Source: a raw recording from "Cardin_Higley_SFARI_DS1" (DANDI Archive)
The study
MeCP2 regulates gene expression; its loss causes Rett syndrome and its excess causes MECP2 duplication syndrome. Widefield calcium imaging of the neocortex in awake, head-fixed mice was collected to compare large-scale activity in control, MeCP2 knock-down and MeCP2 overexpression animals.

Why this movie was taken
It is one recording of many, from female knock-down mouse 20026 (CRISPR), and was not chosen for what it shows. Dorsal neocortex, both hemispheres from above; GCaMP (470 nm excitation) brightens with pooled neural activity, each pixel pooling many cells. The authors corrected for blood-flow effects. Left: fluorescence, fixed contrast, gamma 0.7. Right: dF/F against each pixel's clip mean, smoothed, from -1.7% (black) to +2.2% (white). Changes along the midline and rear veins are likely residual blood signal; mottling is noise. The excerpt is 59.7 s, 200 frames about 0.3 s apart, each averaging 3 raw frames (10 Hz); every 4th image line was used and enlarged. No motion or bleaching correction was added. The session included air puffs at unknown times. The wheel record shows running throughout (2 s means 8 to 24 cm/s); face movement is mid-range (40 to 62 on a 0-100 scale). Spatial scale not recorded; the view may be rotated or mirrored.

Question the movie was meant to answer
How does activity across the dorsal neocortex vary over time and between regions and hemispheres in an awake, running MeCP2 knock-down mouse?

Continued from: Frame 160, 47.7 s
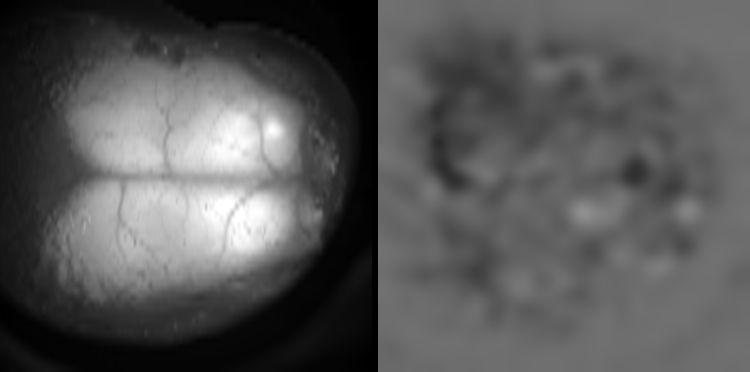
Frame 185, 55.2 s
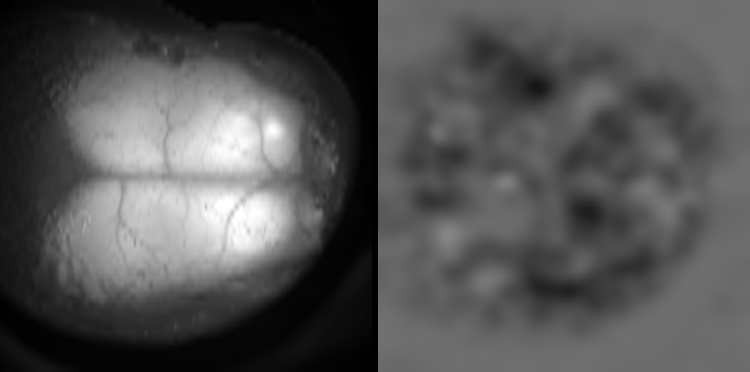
The cortex alternates between anterior and posterior recruitment, then falls into a deep bilateral low state. After a brief bilateral drop at 48.3 s, one hemisphere's posterolateral cortex is slightly raised at 48.9 s while central cortex is low. Anterior areas, probably motor, are then recruited in turn: a patch near the midline is strongest in one hemisphere at 49.5 s and in the other by 50.1 s. This alternation fits separate or shifting motor drive better than tightly matched input.

The pattern then reverses. From 51.6 to 52.5 s anterior cortex is well below average on both sides, while posterolateral cortex, probably visual, is raised until 52.2 s, most strongly at 51.6 s on the side that was poorly recruited at 47.7 s. Opposite changes in front and back sustained for several samples are unlikely to be a global artefact, so they are probably neuronal. That side's weakness was therefore temporary, from changing input or inhibition rather than a fixed deficit.

Activity is near average at 52.8 s, with a modest lateral patch, probably somatosensory, in the other hemisphere. From 53.7 to 54.6 s nearly all cortex is low, slightly less so centrally, suggesting withdrawn shared drive, probably deepened by residual blood signal and by a slow fall in baseline across the clip. Recovery is partial and patchy at 55.2 s; its smallest spots may be noise.

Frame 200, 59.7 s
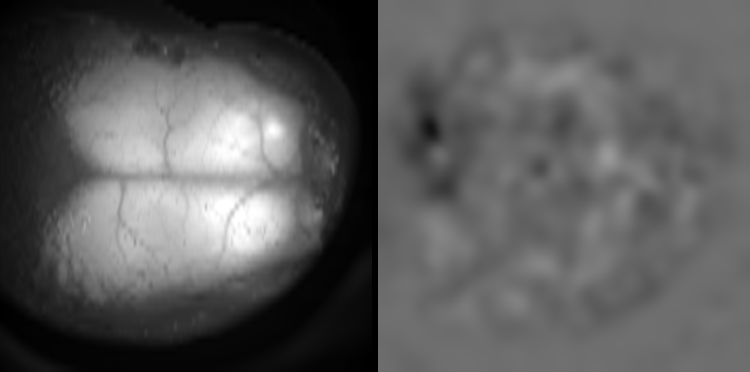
The cortex produces one bilateral posterior response, then passes through a last deep low state and returns to its average. At 55.8 s posterior-medial cortex, more on one side, and areas near the anterior midline are modestly raised; by 56.1 s posterior cortex, probably visual, is active on both sides at about 0.6 to 0.7%, and by 56.4 s mainly an anterior midline patch remains.

At 57.0 s the whole cortex plunges to about 1% below average in one 0.3 s sample, with the sagittal sinus and posterior margin also dark, and it is back near average at 57.3 s. That speed points largely to movement or blood signal. A more lasting decline follows: lateral cortex falls on both sides at 57.6 s while medial cortex is partly spared, and from 58.2 to 59.4 s both hemispheres are low, most strongly in posterior cortex, with central-anterior cortex of one hemisphere less affected at 58.8 s. Withdrawn arousal or thalamic drive fits this bilateral fall despite continued running; the sinus darkens again from 58.8 s, so venous blood or movement probably deepens the late phase.

By 59.7 s both hemispheres are back near average within one sample, too uniformly to be read as purely neuronal. Across the clip, bilateral swings recur with changing side and front-back bias; one animal cannot tie that to MeCP2 loss.

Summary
Dorsal neocortex combines inputs shared by both hemispheres, probably arousal-linked and thalamic, with local and callosal circuits that set where activity grows and how long it lasts. GCaMP reports the pooled result, smoothed by indicator decay. In this running mouse, posterior, probably visual, cortex led a burst at 0.6–0.9 s that peaked across both hemispheres at 1.5 s (mean 1.7%). A modest active state held from 3.6 to 6.3 s, with posterior pulses at 6.9 and 7.5 s. Somatomotor and frontal areas led at 10.2 s, posterior cortex followed at 10.8–11.1 s, and anterior cortex led again at 14.4–15.3 s. Paired mid-hemisphere patches at 33.3–33.6 s were followed by the deepest trough (34.5 s, −1.3%). A bilateral posterior burst at 37.2–38.1 s gave way to anterior activity at 38.7 s, and a one-sided posterolateral response peaked at 39.9 s and faded by 40.8 s. Low states lasting over a second came at about 34–36, 43–45, 53.7–54.9 and 58.2–59.4 s; dips at 13.8, 23.1, 32.4 and 57.0 s were brief, down and up in a sample or two. The baseline also fell by about 0.8% over the minute, which deepens the late troughs. Withdrawn drive, perhaps with inhibition, probably ended bursts.

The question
Partly. The two hemispheres' mean signals are strongly correlated (r = 0.93), but much of this is a global change that often reverses between samples and is shared with the dim rim, so it mixes neural activity, scattered light, movement and residual blood signal. Clearer evidence for neural variation is regional: front and back change oppositely for a second or more (14.4–15.0, 28.2–29.4, 51.6–52.2 s), and posterior cortex can differ by over 1% between hemispheres (39.6–40.2 s). With the global change removed, matching anterior areas still covary (r = 0.68), posterior (0.32) and central (0.21) areas less. In other mice too, coupling is weaker in monocular visual cortex (PMC6510533). Two-second means of cortical signal did not follow wheel speed. Slow swings were about a quarter as large as in this mouse's other clip, which was mostly at rest. Area names are inferred from position. With one knock-down animal in one running episode, the movie cannot say whether any pattern results from reduced MeCP2.

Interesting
1. The anterior rim, near the veins around the olfactory bulbs, darkened abruptly at 0.3, 23.4–23.7, 36.9, 42.0 and 45.6–45.9 s. All but the 42.0 s event were followed within about 1.5 s by a broad or posterior cortical rise larger than at most random times. A startle, body movement or air puff could cause both. Confidence is moderate for the association, which was found after the fact, and low for the cause. Align it to puff times, eye and body video, and calcium-independent fluorescence.

2. Posterior dominance changed hemispheres within 0.3 s to a few seconds (23.7 to 24.0 s; 37.2 to 38.1 s; 37.5 to 39.9 s). This could reflect lingering inhibition or alternating sensory input. Confidence is moderate for the switch, low for the cause. Test it across many bursts, with whisker and eye video from both sides, and by silencing one side.

3. Paired mid-hemisphere patches appeared at 33.3–33.6 s and were nearly gone by 33.9 s, just before the deepest trough. They may be a somatomotor response to a stride, body movement or puff, followed by inhibition or blood-volume change. Confidence is moderate that they are neuronal, although one overlies a vein, and low on the trigger. Align similar events to paw tracking and puff times, and map limb areas by touch.

